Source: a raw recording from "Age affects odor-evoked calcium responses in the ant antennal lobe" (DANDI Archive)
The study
The authors image odour-evoked calcium signals in the antennal lobe of living clonal raider ants (Ooceraea biroi), asking whether odour coding differs between about two-week-old, nurse-like and two-month-old, forager-like workers. Ants received five general odorants and two alarm pheromones, at 3% or 48% in paraffin oil, or the oil alone.

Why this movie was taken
It is one recording of that collection, not chosen for what it shows and possibly uneventful. A 61-day-old worker (line B; ie1-DsRed, ObirOrco-QF2, 15xQUAS-GCaMP6s) gets 3% 4-methyl-3-heptanol, an alarm pheromone, triggered from 2.4 to 7.4 s (file notes say 3 s). GCaMP6s reports calcium in Orco-positive olfactory sensory axons in the glomeruli. Two-photon, right lobe; lateral up, anterior right, though the picture may be rotated or mirrored. Top row: mean of 4 planes 25-70 µm deep; bottom: 4 planes 85-130 µm. Left: fluorescence. Right: dF/F against the first 3 volumes (dark grey none, brighter a rise, black a fall). 40 volumes, 1.21 s apart, 0-47.18 s; 0.385 µm per pixel. Only 8 of 33 planes are used, aligned in x and y; depth motion (flicker, mottling) and bleaching are uncorrected.

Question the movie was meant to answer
Does calcium change in the antennal lobe around the odour, where and when, and can it be told from motion or bleaching?

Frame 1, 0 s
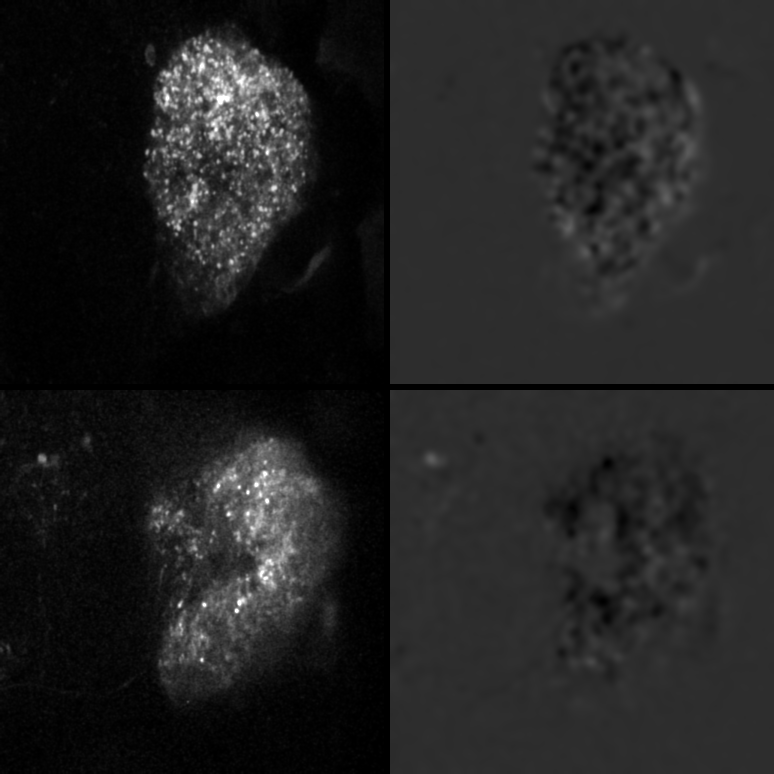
The ant's antennal lobe is at rest before the odour, filled with axon endings of Orco-positive olfactory sensory neurons. Each neuron usually expresses one odorant receptor alongside the co-receptor Orco, and neurons sharing a receptor converge on a glomerulus, of which this species has about 500. When an odorant opens these receptor channels in the antenna, spikes travel down the axons and calcium enters their terminals, where GCaMP6s brightens and the axons pass the message to projection neurons and local interneurons, which are unlabelled here. The experiment asks which glomeruli 4-methyl-3-heptanol recruits; earlier work in this species found that alarm pheromones activate only a few.

The superficial planes show a dense field of bright puncta, probably axonal varicosities or terminals, while deeper the labelled neuropil curves around a dimmer core that perhaps holds fibre tracts or Orco-negative tissue. This resting glow reflects expression and basal calcium together, so brighter areas are not necessarily more active. The dF/F map has fine dark and light mottling and a pale rim along one edge, without a coherent glomerulus-sized rise. Because this volume belongs to its own baseline, the pattern most likely reflects small tissue shifts and noise, which a real response must exceed.

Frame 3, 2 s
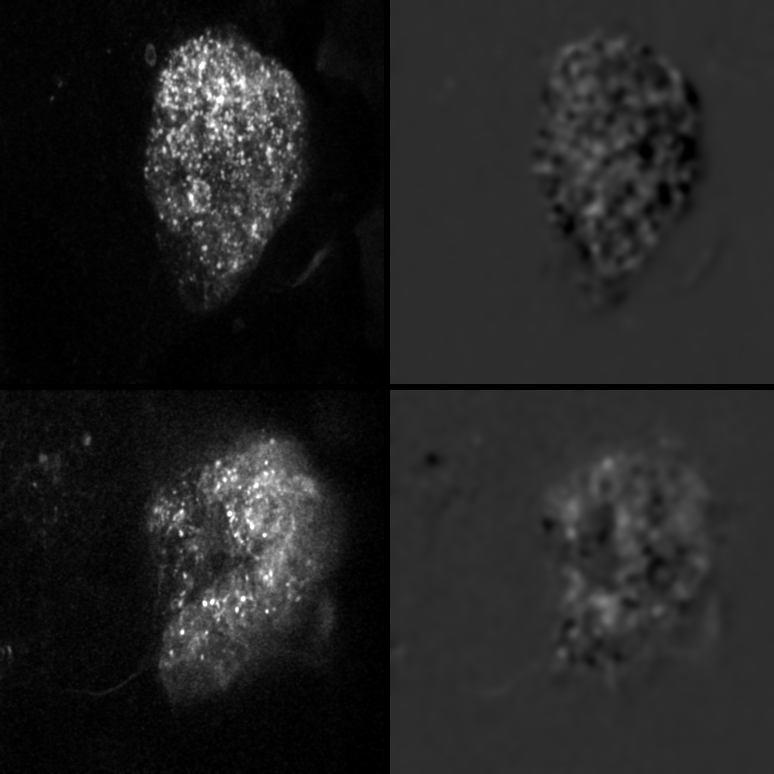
The antennal lobe seems to have moved rather than responded. Between 0 and 1 s the sensory axon terminals kept nearly the same arrangement, but by 2 s many puncta were replaced by others, the superficial lobe narrowed along one flank, and a thin fibre became clearer beside the deep neuropil. Calcium entry would brighten terminals in place; it would not exchange them or redraw the lobe's edge. The brain of this living ant probably shifted in depth, perhaps pushed by haemolymph pumping or muscle contraction, bringing different terminals into the imaged planes. One small ring of puncta now visible in the superficial lobe may be the labelled rim of a glomerulus.

The dF/F map fits this. Superficial rises and falls are interleaved and nearly cancel, while about four fifths of the deep neuropil brightens, by only 7% on average, as would happen if more brightly labelled terminals entered those planes; a spot outside the lobe flips from rise to fall. Partial reversal of the first map is expected because these three volumes form the baseline. The trigger is only just due, so odour has probably barely reached the antenna, if at all.

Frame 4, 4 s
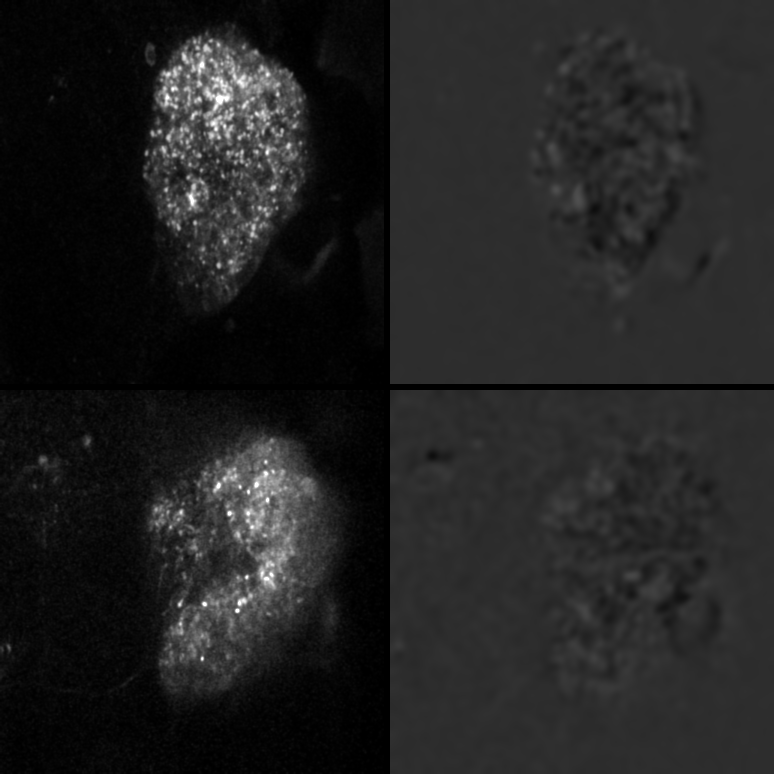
The antennal lobe shows no clear calcium response yet, although the odour trigger has been on for about a second. In the sensory axon terminals, dF/F has become weaker and more even than at 2 s, with small rises still lying beside small falls. The brain has probably moved partway back toward its average baseline depth: the fibre beside the deep neuropil has faded, many bright deep puncta are gone, and a dark crescent now marks that neuropil's edge where a pale one lay before.

Two places are worth following. The small superficial ring of puncta persists, which strengthens the idea that it is a real structure, and carries a faint rise. A small deep patch has also brightened slightly, but dark spots flank it, as displacement would produce. Neither exceeds the earlier mottling. Odour may still be travelling to the antenna, and GCaMP6s needs a few hundred milliseconds to brighten, so this silence does not yet argue against a response.

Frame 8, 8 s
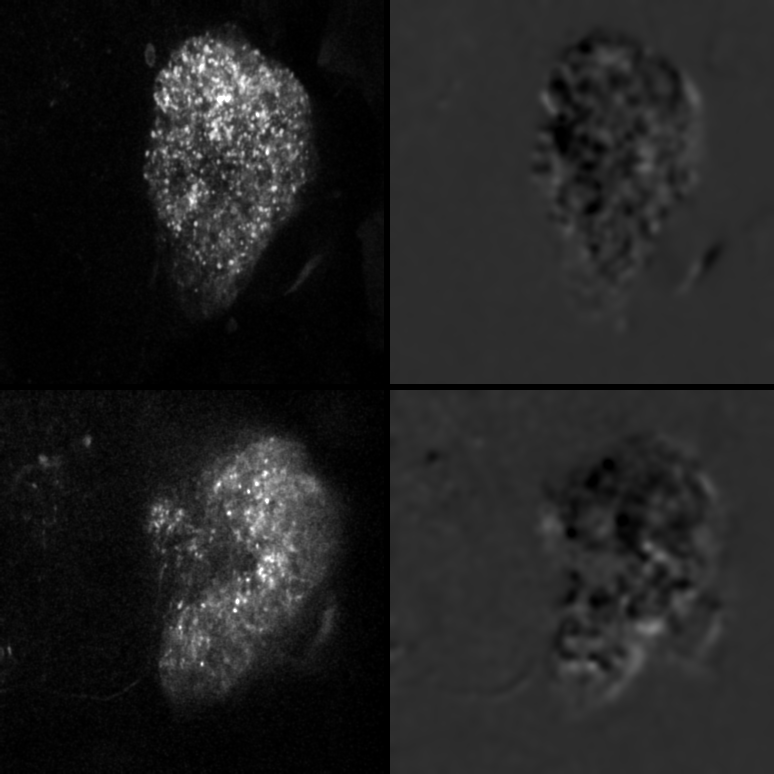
The sensory axon terminals still show no convincing odour response, although the trigger has now run its course and the slow GCaMP6s signal should have had time to build. The brain is mostly moving instead: dF/F mottling strengthens at 5 s, eases at 6 s, then grows through 7 and 8 s. By 8 s, falls fill much of the lobe while pale rims line its outer margins, and a strand-like structure outside the superficial lobe makes an adjacent fall and rise, as displaced tissue would. Bleaching may deepen the falls, but cannot explain the partial recovery at 6 s or the paired edges.

One place deserves watching. At the deep neuropil's outer margin a smooth patch rises faintly, to about 10% at 7 s and again at 8 s, as the trigger ends. That is hardly more than the mottling around it, so it is not yet a response. The small superficial ring has lost its faint rise, and the pale streaks among deep terminals beside the core shift position and lie against dark ones. A weak response could be hidden there, and any glomerulus in the unused planes would be missed.

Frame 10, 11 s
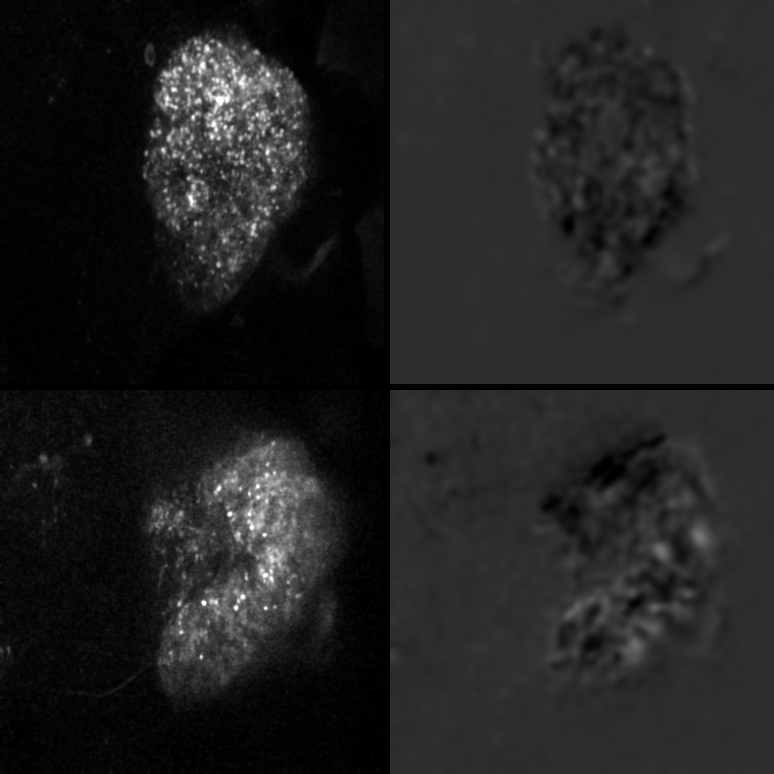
A small group of sensory axon terminals in the deep neuropil may now be gaining calcium, though the evidence is weak. At the neuropil's outer margin, a compact rise about the size of a small glomerulus grows from about 10% at 8 s to 20% at 10 s and 30% at 11 s, staying in nearly the same place while the mottling around it rearranges. A second patch nearer the core also holds its position, but it lies among dark streaks and is less convincing. The outer-margin rise began as the trigger ended, and growing for a few seconds more does not rule out an odour response: in other recordings of this collection, glomeruli given stronger stimuli kept brightening until about 11-12 s. A single trial cannot separate this from lingering odour, unrelated firing or slow tissue drift.

The brain is still moving: at 10 s the superficial mottling eases, then by 11 s a sharp band of falls lines the deep neuropil's inner upper edge. The small superficial ring is clear again without a distinct rise, so its earlier dimming was probably displacement.

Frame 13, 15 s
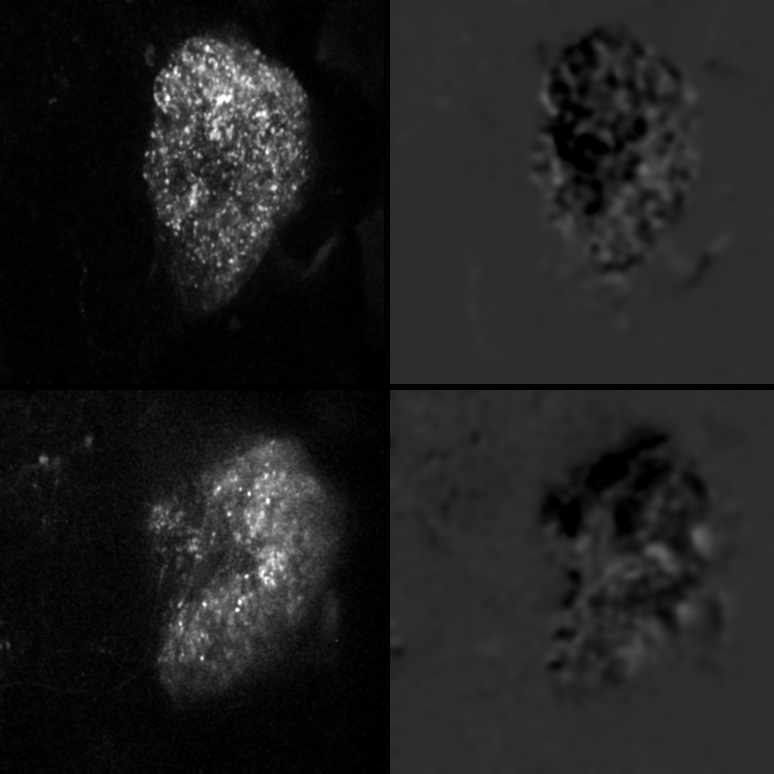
The antennal lobe shifts abruptly between 13 and 15 s, after two relatively settled volumes. In the superficial lobe, a broad cluster of deep dF/F falls appears along one flank within a single volume. Lower basal calcium in the sensory axons, for instance from presynaptic inhibition, could dim terminals too. Here, however, puncta are rearranged, the small ring of puncta loses its outline, the fibre beside the deep neuropil becomes hard to see and faint thin fibres emerge outside the lobe. Different tissue has therefore probably entered the imaged planes. Bleaching would be more gradual.

The deep outer-margin rise peaks at about 34% at 12 s and eases to 27% at 13 s and 23% at 15 s. Its surroundings dim as well, so it stands out from them almost as much as before; most of the easing is therefore shared with neighbouring tissue rather than a decay of calcium at this site. Another rise paired with a dark crescent now lies farther along the same margin, and the patch nearer the core has become a streak, so displacement remains a rival explanation and an odour response remains unproven.

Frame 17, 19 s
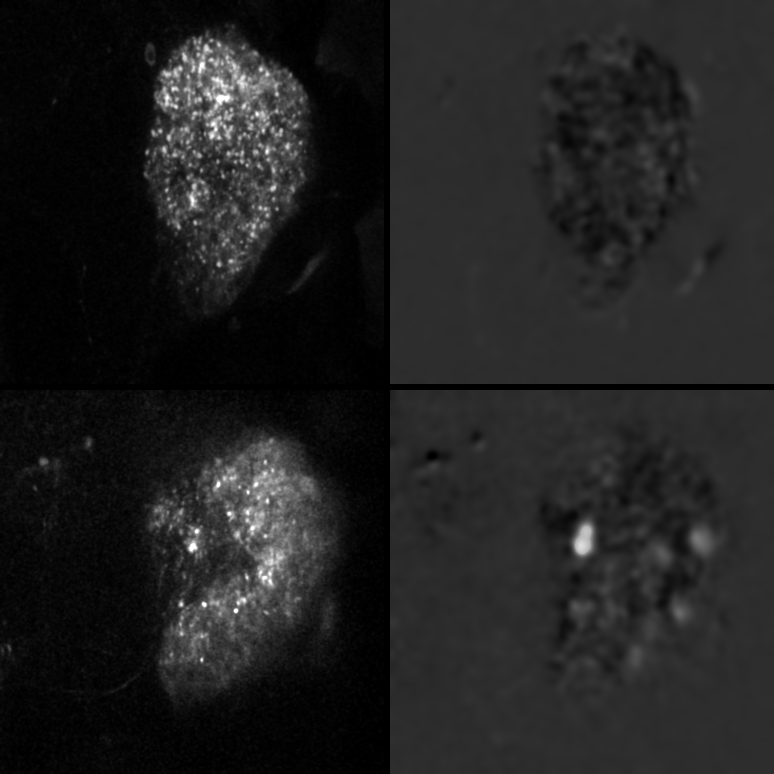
A compact group of sensory axon terminals now gains calcium, the clearest activity so far. It lies at the edge of the dim core, across from the main deep neuropil and some 10-15 µm from the small cluster there. The same faint puncta were already present; they show almost no rise at 15 s, gain about a third by 16 s and have roughly doubled in brightness by 18-19 s. They brighten in place, over an area about 8 µm across that would suit a small glomerulus or part of one.

Motion is a poor explanation: from 15 to 18 s the lobe keeps much the same position, yet the rise climbs throughout, and it then holds when the lobe moves at 19 s. Bleaching could only dim it. Its cause is less certain, because it begins about 8 s after the trigger ended. Late or lingering odour, spontaneous firing or other sensory input could all drive these axons. In other recordings of this collection, clear responses to other odours began during the trigger or within about a second of its end, so a direct response would be unusually slow.

The outer-margin rise is back at about 35% and stays there through both positions, which favours a local source, although drift remains possible.

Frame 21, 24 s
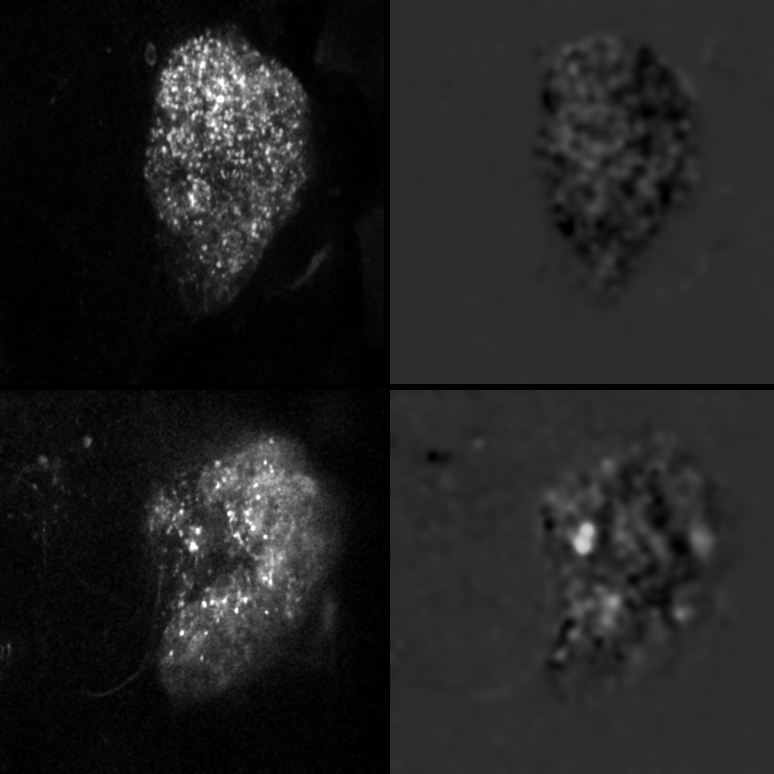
The active sensory axon terminals across the dim core reach their highest calcium near 22 s, at about twice their baseline brightness, and ease only slightly by 24 s. GCaMP6s signal would normally fade within a few seconds once calcium fell, so these axons are probably still firing, perhaps because odour lingers or because they fire spontaneously; slow clearance of calcium from the terminals is another possibility.

The brain meanwhile seems to alternate between two main positions. The volumes at 21 and 24 s share one mottling pattern, with a pale patch in the lower deep neuropil; those at 22 and 23 s lose that patch and show broad falls in the upper part. The patch is therefore probably displacement. The active terminals change only from a rod to a two-lobed outline and their average signal hardly differs between positions, which makes motion a still weaker explanation for their rise.

The outer-margin rise is equally steady, at about a third above baseline in both positions. A smaller one farther along that margin also survives but varies more. Modest glomerular activity is plausible in both, but slow drift remains possible.

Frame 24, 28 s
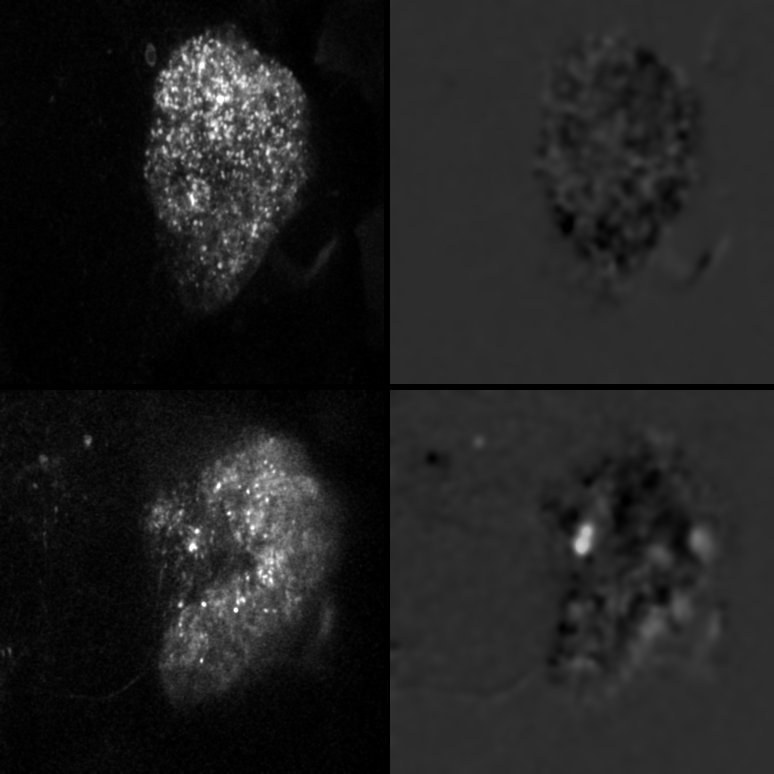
The sensory axon terminals across the dim core now begin to lose calcium, about 9-12 s after their rise began. Their signal falls from nearly twice baseline brightness at 24 s to about three quarters above baseline at 27 and 28 s. The brain's position does not explain this: at 28 s the lobe lies much as it did at 22 s, yet the terminals are about a quarter weaker, and the tissue around them hardly changes. Firing has therefore probably begun to taper, or calcium is being cleared slowly. The signal is still strong, both at 25 s, when mottling is marked, and at 27 s, when it nearly subsides.

The calm volume at 27 s is the best test of the weaker sites: the outer-margin rise and the smaller one farther along that margin remain compact there, supporting modest glomerular activity. By 28 s the smaller one blends into a pale band along the lower margin, so it is less secure.

The lower-neuropil patch holds at 25 s, fades at 27 s and is gone by 28 s, as falls spread through the upper part, fitting displacement. The intermediate state at 27 s means my two-position description was too simple.

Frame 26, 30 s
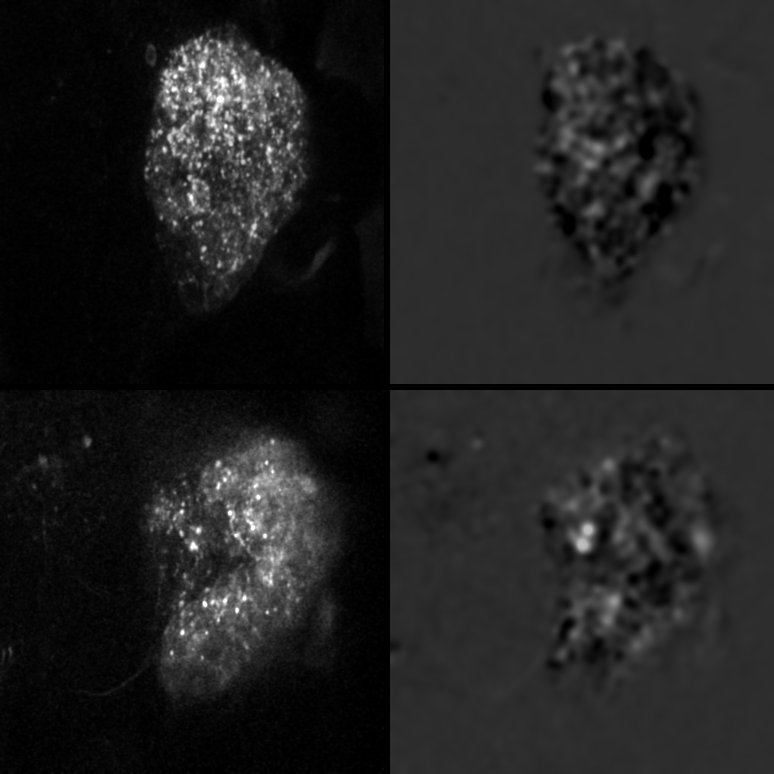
The active sensory axon terminals across the dim core continue to lose calcium, from about 70% above baseline at 29 s to 64% at 30 s, some 14 s after the rise began. The brain shifts over the same interval: the lower-neuropil patch returns, new puncta line the deep neuropil beside the core, superficial mottling strengthens and the terminals regain a two-lobed outline. That return is useful, because the same tissue was in the planes at 24 and 25 s, when these terminals were clearly brighter. The fall is therefore mostly a real decline, as slowing firing or slow clearance of calcium would produce, while position mainly changes the outline of the active patch. Bleaching is too small to account for it, since neighbouring tissue has barely dimmed since 24 s.

The outer-margin rise holds at about a third above baseline through both volumes, so its calcium shows no matching decline. The smaller one farther along nearly disappears into the mottling, leaving it the least secure candidate.

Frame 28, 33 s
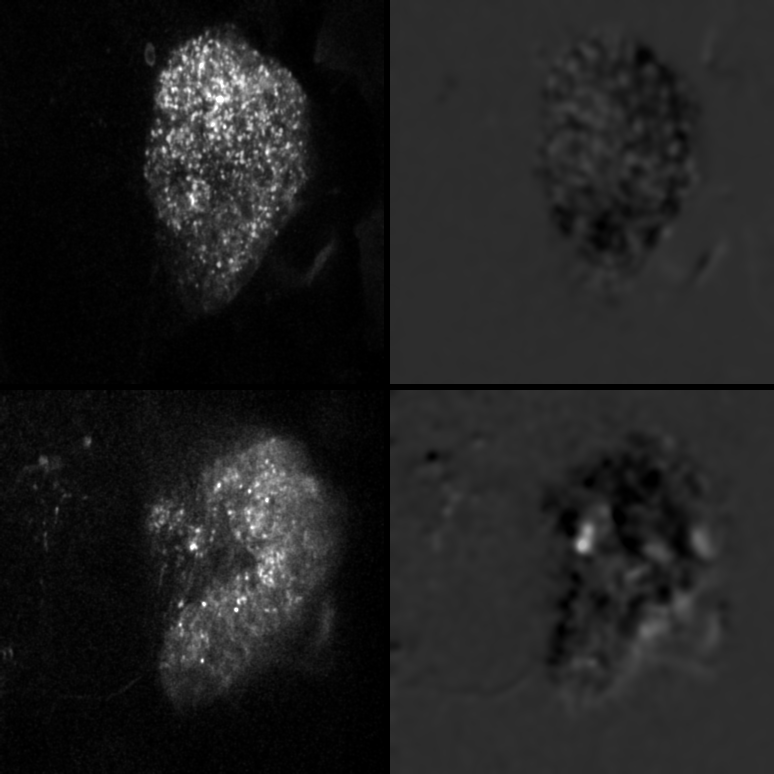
The sensory axon terminals across the dim core have lost about half of their peak signal, roughly 11 s after that peak. They are about 60% above baseline at 31 s, when the brain stays in nearly the same position, and 50% at 33 s. By then the lower-neuropil patch has gone, falls fill the upper deep neuropil and the superficial mottling subsides, as the imaged planes return to a position much like that at 22 and 28 s. The rise becomes a rod again, but it is dimmer than at 28 s and only half as strong as at 22 s, so a steady decline explains the weakening better than depth does. Such a fall is slower than GCaMP6s itself lets go of calcium, which takes a second or less (PMC5138832), so firing is probably tapering or calcium is being cleared slowly.

The outer-margin rise is slightly weaker, though it looks clearer at 33 s because the mottling around it subsides. The smaller one farther along reappears within a pale band that extends beyond the neuropil edge, which suggests displacement. The superficial terminals show no compact rise.

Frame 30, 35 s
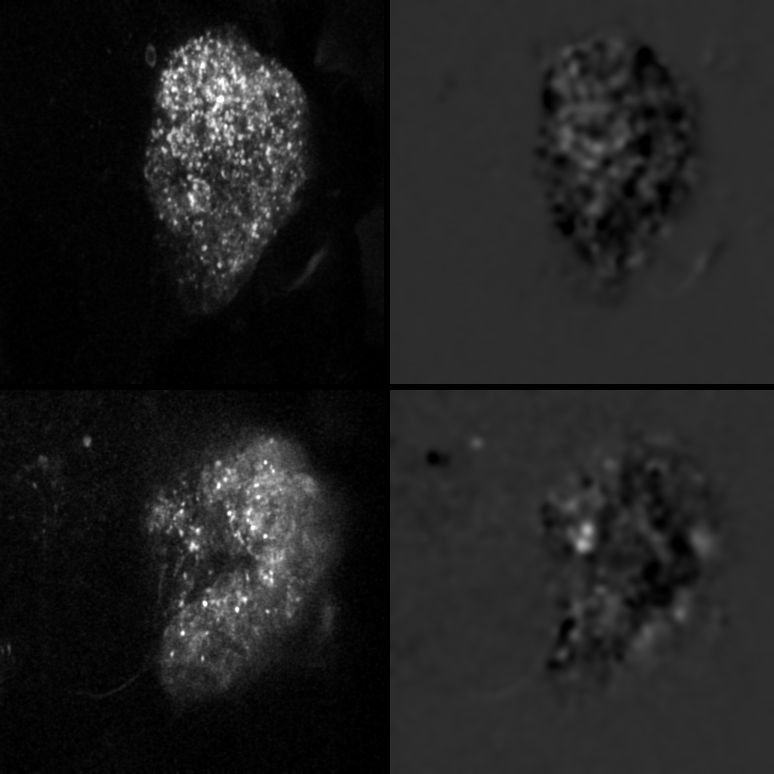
The sensory axon terminals across the dim core still carry raised calcium about 19 s after their rise began, but only about half of what they reached at 22 s. At 34 s the brain passes through a relatively settled state, with falls and superficial mottling both weaker, and the rise stands out as two touching spots, probably separate clusters of terminals within one glomerulus or in two neighbouring ones. By 35 s other pale patches appear beside it as superficial mottling surges and a faint lower-neuropil patch returns; the average signal of the active terminals falls only slightly, in line with their steady decline.

The outer-margin rise is compact in both volumes, at about 20%, down from a third at 30 s. Broad falls have spread through the tissue around it, however, and its contrast with that tissue has fallen much less, so part of the drop is probably shared dimming from depth or bleaching. I leaned too far toward displacement for the smaller one farther along: as the pale band beyond the neuropil fades at 34 s, a compact spot remains and persists at 35 s. Modest local activity is thus plausible, though drift remains possible.

